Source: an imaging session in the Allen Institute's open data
# Three motor cortex cells wait for a spout that noise is moving

A thirsty mouse was meant to draw a water spout towards her mouth by activating one neuron in her motor cortex. She succeeded on 165 of 168 trials, yet the chosen neuron had almost nothing to do with it. Its signal was so noisy, and lay so close to the threshold, that random flicker carried the spout in. In effect the mouse was waiting for a spout that arrived by itself after about five seconds.

Her cortex marked that wait. Three of the 29 recorded cells came on when the spout withdrew, stayed on as it crept back, and shut off when she began to lick. Much of what looked like activity in the other cells was the brain itself moving by a few micrometres, in the same way on trial after trial. The session separates three things that are easily confused: control of a machine, activity while awaiting a reward, and movement of the tissue.

## The system and the experiment

The upper layers of motor cortex combine sensory and thalamic input and pass it to the deeper neurons that command movement. A brain-computer interface gives one of these upper-layer cells an artificial output. In published work with this task, mice raised the activity of that "conditioned" cell within minutes, and more than that of its neighbours (Daie and colleagues, 2026, bioRxiv preprint).

Here a two-photon microscope followed 29 hand-picked cells, 120 µm deep in primary motor cortex, near the top of layer 2/3, at 58 frames per second. The mouse was a seven-month-old, head-fixed female carrying a Cre-dependent Cas9 gene. The records name no fluorescent indicator, cell type, gene edit or training day. I assume that brightness reports calcium, and so roughly follows firing. Each "cell" is a small patch of image that also collects light from surrounding fibres, and changes are given as percentages of its average brightness.

Three minutes of rest preceded 32 minutes of task. Before each trial the spout withdrew by 7 mm, and a tone sounded 0.75 s after it began to move. The spout then advanced whenever the conditioned cell was brighter than a threshold, faster for larger excesses. If it arrived within 10 s, a lick released water. It then stayed at the mouth for at least 3 s, until the cell's signal had been briefly low.

The mouse was engaged. On 156 of the 165 rewarded trials her tongue reached the spout before it had finished its journey, typically with 1 mm to go and half a second before the water. She then licked for about 2.6 s at nearly six licks per second.

## Noise brought the spout in

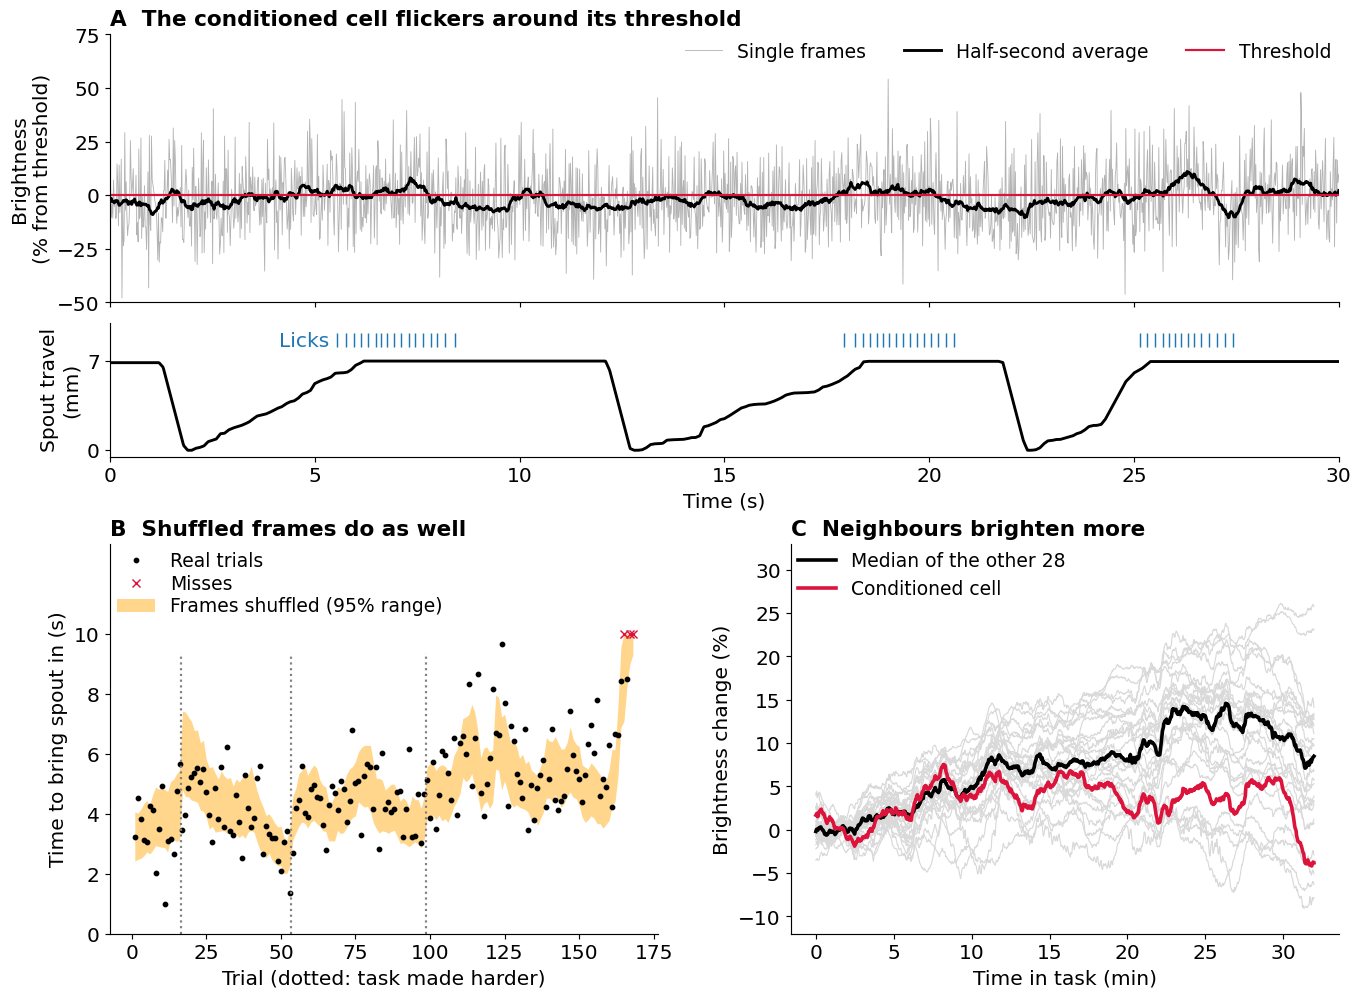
The conditioned cell showed no large, distinct calcium events. Its brightness scattered by 15% from frame to frame, and 84% of that variance was unrelated from one frame to the next, as expected of photon noise. Another tenth was a fast ripple, probably from the instrument. Slow changes of the kind calcium produces made up about 5%. The threshold lay only 2% above the cell's mean, so 44% of all frames crossed it (panel A).

The mechanism is a ratchet. A randomly bright frame pushes the spout forward, while a randomly dark one does not pull it back. The cell's own frames, shuffled within each minute to destroy any link to the trial, would have earned 166 rewards (95% range 164 to 167), against the real 165. The spout would have taken a median of 4.6 s, against the real 4.7 s (panel B). Even the cell's signal during rest, before any water was offered, would have earned about 150. With the flicker averaged away over half a second, the same cell would have earned only 11.

Real trials varied more than shuffled ones. Part of the reason is that the control signal sometimes stuck at one value, which produced several of the fastest arrivals.

## The conditioned cell gave no sign of learning

The spout's response to the cell was turned down three times, to half its starting value in the end, and the median journey lengthened from 3.4 to 5.6 s. After the first change, trials sped up again in a way that resembles a learning curve. The shuffled frames reproduce that recovery, so it came from slow changes in overall brightness and not from well-timed activity.

A sustained rise in firing could be a learned strategy, but this rise was not special to the conditioned cell. During the recovery it brightened by 5%, against 3% for its median neighbour, and six neighbours gained more. Between the first and last 40 trials it brightened by 3%, while its median neighbour brightened by 11%, and 23 of the 28 neighbours gained more (panel C). During the approach it stood 0.9% above its running average in the first 40 trials and level with it in the last 40. The only three misses came in the final four trials, when its baseline sank by 8%.

Slow drift in focus or in the tissue is the likeliest cause. My interpretation is that the circuit had little to learn from, since water came almost regardless of what the cell did. The session says nothing about whether this mouse could learn with a cleaner signal.

## The brain moved in step with the trial

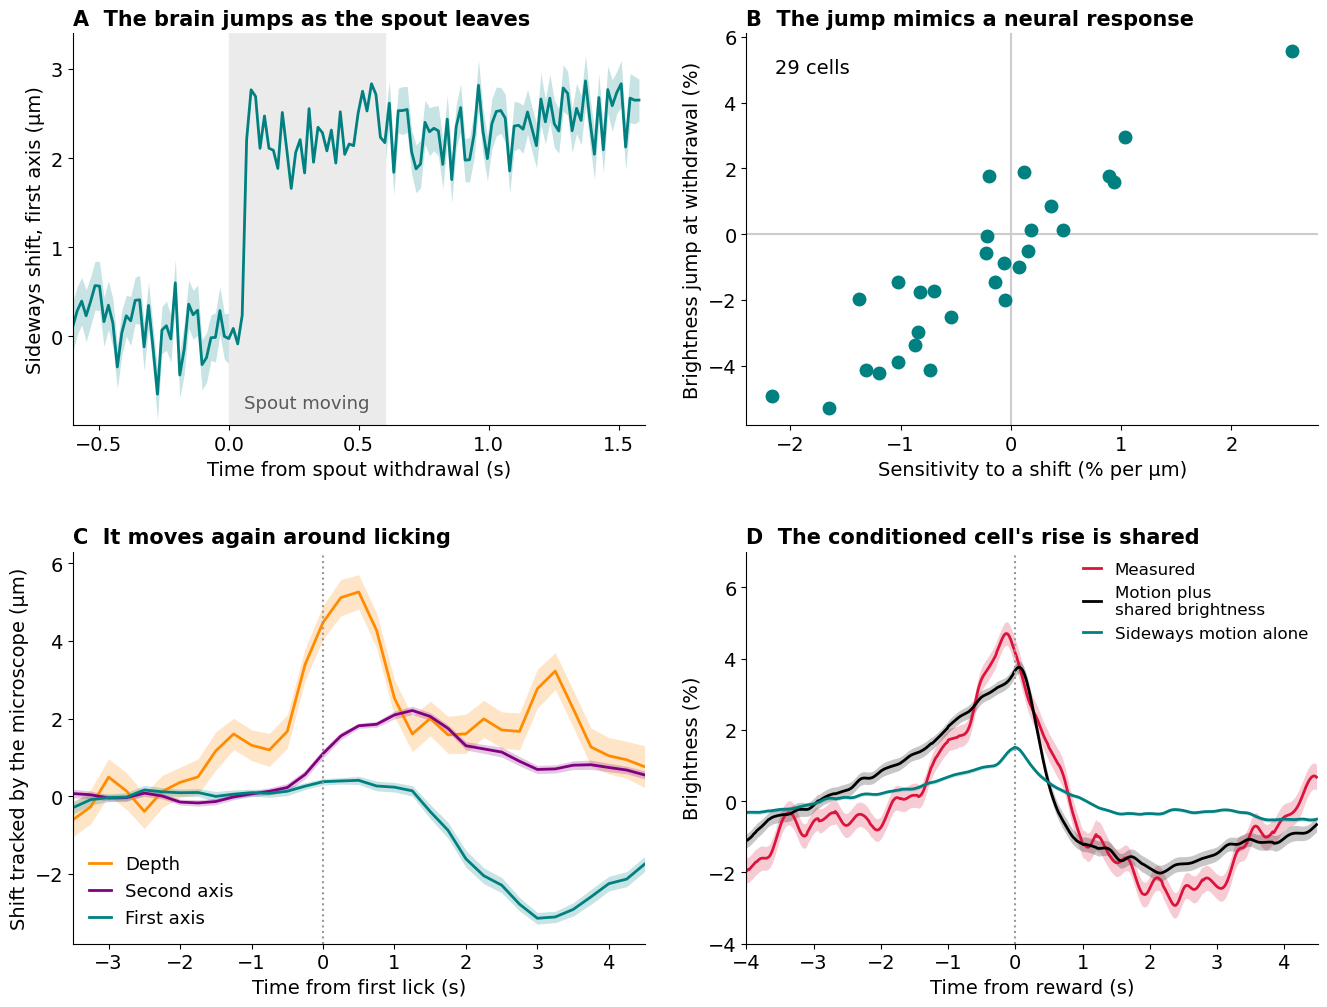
All 29 cells changed brightness with the trial more reliably than chance, typically by 7% from peak to trough. Yet a cell also brightens or dims when it slides relative to the patch being measured. The microscope re-centred those patches about once a second, which revealed each cell's sensitivity to a known shift: typically 1% per micrometre, with a direction of its own.

Within about 80 ms of the command to withdraw the spout, some cells brightened by up to 6% and others dimmed by up to 5%. This looks like fast excitation and inhibition, but the pattern closely matched the cells' sensitivities to displacement (correlation 0.9, panel B). The tissue had jumped sideways by about 2 µm (panel A). It moved the same way on 89% of withdrawals and did not habituate, measuring 2.1 µm early in the session and 2.2 µm late.

The shift outlasted the motor's movement and did not reverse as the spout returned, but only as drinking ended. That favours a quick change of jaw or body posture over vibration of the apparatus, although no video was available to confirm it.

The tissue moved again around the first lick (panel C). In the microscope's own tracking it barely moved along a second sideways axis during the approach, then shifted by about 2 µm as licking began. It also moved about 5 µm in depth, of which about 1.5 µm came a second or more before the tongue touched the spout. The mouse may have been adjusting her posture to reach it.

Motion, together with brightness shared across the field, predicted about half of the trial-locked variation in all 29 cells, each predicted from the others. The share was two thirds in the 22 that fitted this pattern, where sideways motion alone gave 37%. The shared brightness could come from movement in depth or from real activity in the surrounding fibres.

The conditioned cell was among those 22. It brightened by 5.4% on the way to reward, just as a trained cell should, but its neighbours predicted 4.6 of those points, only 1.6 of them through sideways motion (panel D). The remaining 0.8 could be its own firing, or could arise simply because bright moments finish trials. The seven cells that broke the pattern most clearly are described next, with motion and shared brightness subtracted.

## Three cells stayed on while the spout was away

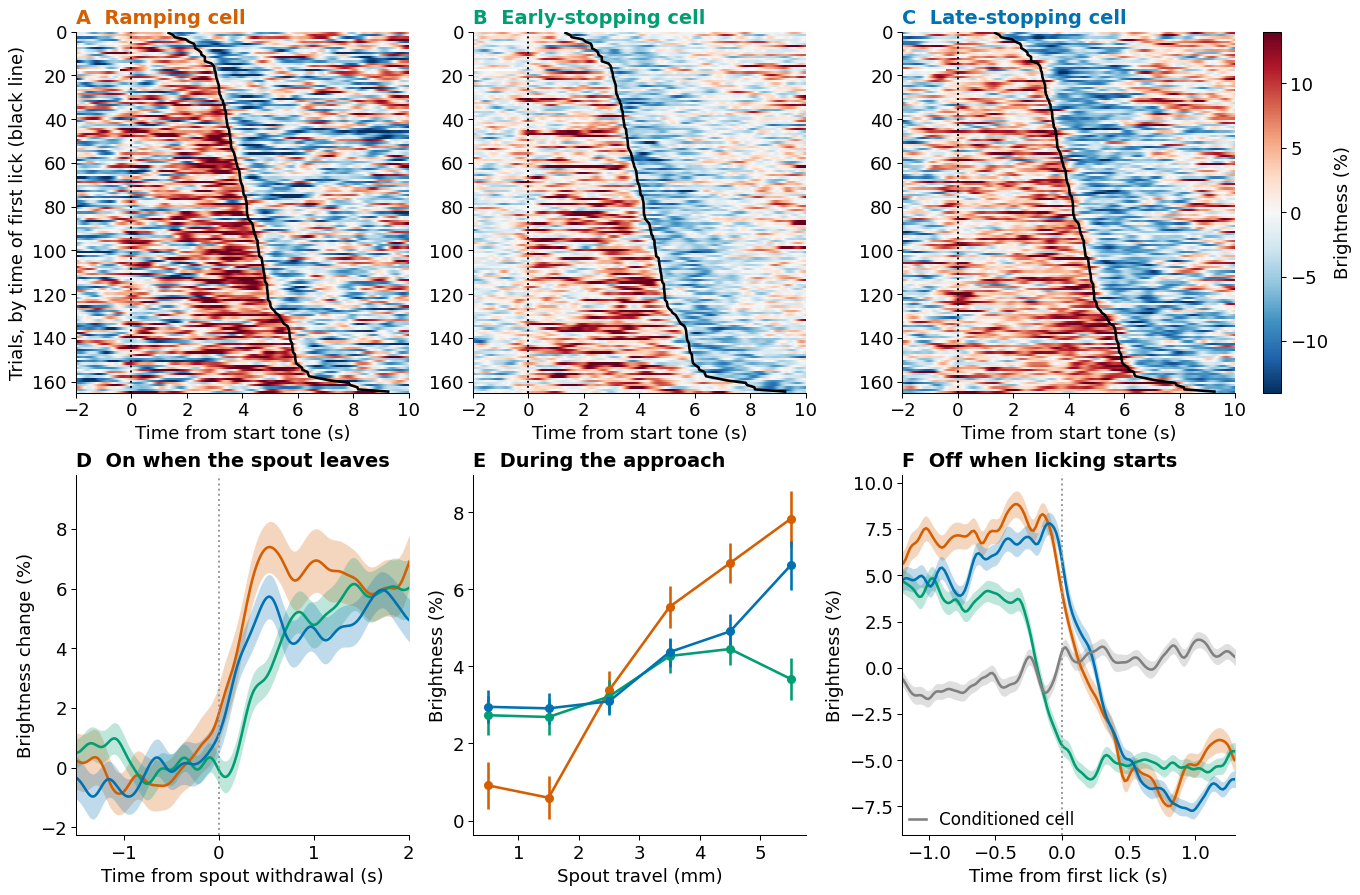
Three cells were active throughout the approach, however long it lasted (panels A to C). I call them waiting cells, as a description of their timing.

Their activity began with the withdrawal of the spout, ahead of the tone. On 64 trials in which the drinking bout had ended at least 3 s earlier, they rose by 4 to 6.5% within a second of withdrawal (panel D). In two of them this early rise appears only once the tissue jump is subtracted, but by two seconds all three were about 4% brighter with nothing subtracted. The tone itself added no detectable fast response in any of the 29 cells.

These cells were not merely active whenever the tongue was still. During long pauses, with the spout parked at the mouth and no licking, they were 6 to 10% dimmer than during the next approach. Something about the moving spout, the coming reward or the posture that went with them was driving these cells.

One cell ramped. It climbed by about 7% between the first and sixth millimetre of travel (panel E). Because the spout's speed varied, distance and elapsed time could be partly separated. The cell gained 1.4% per millimetre (95% interval 0.8 to 2.2), with no reliable further effect of elapsed time. The time remaining until the lick described the ramp at least as well, however, so the cell need not be signalling the spout's position. Of the other two, one held a plateau and the other climbed about half as much.

Sustained activity before an instructed lick is well known in mouse frontal cortex. Much of the widespread activity in such delays accompanies small preparatory movements (Esmaeili and colleagues, 2021, Neuron). The tissue shifts at withdrawal and before the lick suggest that this mouse was making such movements. The ramping cell could therefore be receiving sensory evidence of the spout's nearness, preparing the lick, or helping to hold a posture. It was not connected to the spout, so a rise before reward in this task need not mean that a cell is taking part in control.

## They switched off at different moments around the first lick

All three cells fell by 9 to 12% around the first lick, each doing so on at least 95% of rewarded trials. No other cell fell by more than about 5% at that moment, and the same three stood out in odd and even trials. The fall was already present in the first third of the session, although in one cell it then grew from 7 to 10%.

That cell stopped early. It was halfway down 0.1 to 0.2 s before the tongue touched the spout. The ramping cell reached halfway 0.1 to 0.3 s after contact, and the late-stopping cell about 0.3 s after (panel F). The exact times, and the order of those last two, depend on how motion is subtracted, but the early cell leads with or without subtraction. Since fluorescence lags firing, its activity probably ended earlier still.

Water was not the trigger. On 41 trials in which licking began more than 0.7 s ahead of the reward, the cells had already dropped by 6 to 10% before any water came. Motion is also a poor explanation. The falls were almost the same size with and without its subtraction, and the late-stopping cell would have needed a sideways shift of about 13 µm, several times what occurred.

A plausible mechanism is that the command to start drinking ends the waiting state, either by recruiting local inhibition or by removing the input that sustained it. The early cell stops too soon to be responding to tongue contact, whereas the later two could be influenced by touch.

Whether any lick would do is unresolved. Across 13 stray licks or short bouts away from rewards, the late-stopping cell fell on 11, the ramping cell on 7 and the early cell on 5. But most of these licks came with the spout parked, when the last two cells were already 5 to 7% below their usual level before a lick and had little activity to lose.

## One waiting cell was already active at rest

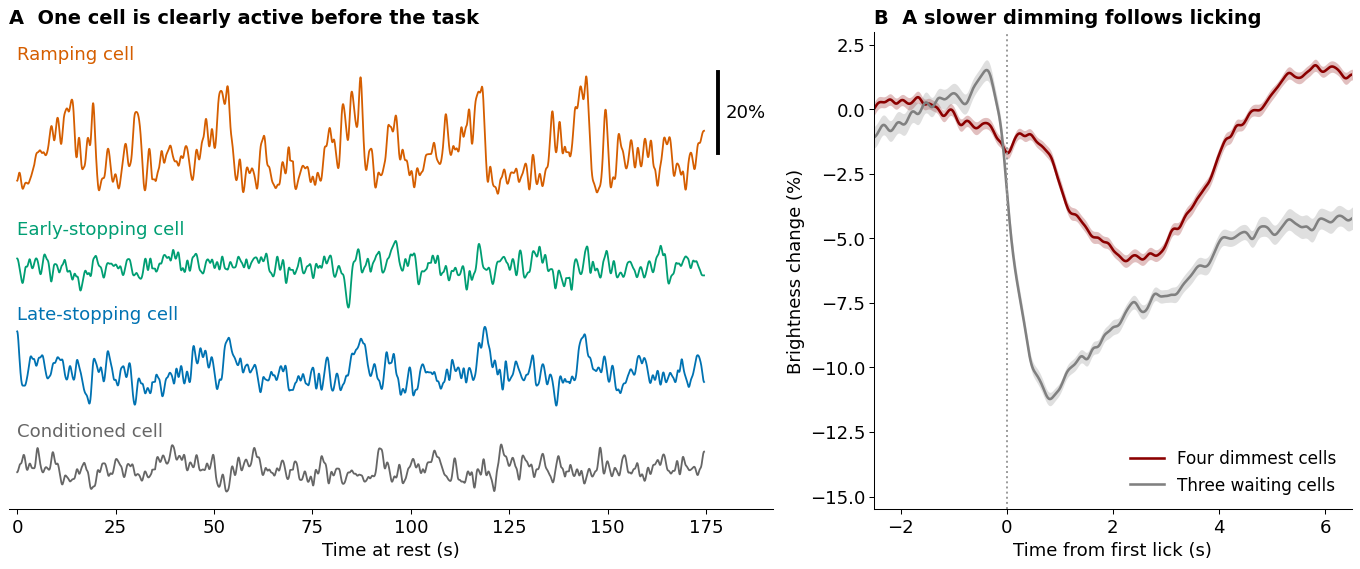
Before the task, the field was nearly silent at this recording's sensitivity. The exception was the ramping cell, which produced 14 peaks of 15 to 24% in three minutes, each lasting from about one to seven seconds (panel A). The other 28 cells produced three such peaks between them, and the conditioned cell none. Large private events in an otherwise quiet field are the best evidence that the ramping cell's signal is neural.

Its slow fluctuations were about as large at rest as in the task, 6.4% against 6.8%. The task appears to have given a schedule to activity the cell already had. The other two were recruited: the late-stopping cell's fluctuations grew from 2.8 to 5.7%, and the early-stopping cell's from 1.7%, an ordinary value for this field, to 4.6%.

The ramping cell also shared fluctuations with the other two beyond their average trial pattern. It correlated at about 0.4 with the late-stopping cell and 0.2 with the early one, while a typical pair was near zero. The first partnership was faintly visible at rest (about 0.2), though that evidence is borderline, and the second was absent. The three were not a closed group. The ramping cell's closest partner (0.45) was a fourth cell, which also brightened by about 4% at withdrawal but did not switch off at the lick.

Common input is the simplest explanation. The ramping cell's resting activity weakly accompanied tissue movement (correlation 0.2 to 0.3), so my guess is that this input concerns posture or arousal, although the cell is also among the most sensitive to displacement. No pupil or body measurements were available to tell those apart.

## A slower dimming may be blood

Four other cells dimmed after the mouse began to drink, on a different schedule (panel B). Their main fall began nearly a second after the first lick, reached 6% at 2.5 s, and gave way to a small overshoot near 6 s. It appeared on 160 of 165 trials and was equally deep after short and long bouts of licking.

These turned out to be the four dimmest cells during the task, about 20% darker than the median, though only 9% darker at rest. A vessel lying above them would explain both the darkness and the dimming, since it would cast a standing shadow that deepens when it dilates. Blood is known to cause behaviour-locked changes in two-photon signals, even in neurons carrying a marker that is insensitive to activity (Yogesh and colleagues, 2025, eLife). The delay here suits a vascular response.

This remains a guess. No image of the vessels was available, brightness did not predict dimming among the remaining cells, and slow inhibition of these four cannot be excluded.

## What the session leaves open

Most cells showed nothing that could be confidently assigned to their own firing. Small trial-locked remainders survived in nearly all of them, and one cell brightened by 3.5% just after reward, but imperfectly removed motion could produce effects of that size. With noise this large, sparse firing would also go unseen. Three in 29 is therefore a count of clear cases among hand-picked cells in one mouse, and no estimate of how common waiting cells are.

What those three show is that a few upper-layer cells can span the interval from the loss of a spout to the first lick, stretching to fit each trial, while the animal has almost no influence over its length. Such cells are already active when the interface needs activity. Whether learning builds on them when the reward truly depends on a neuron is a question this session cannot answer.

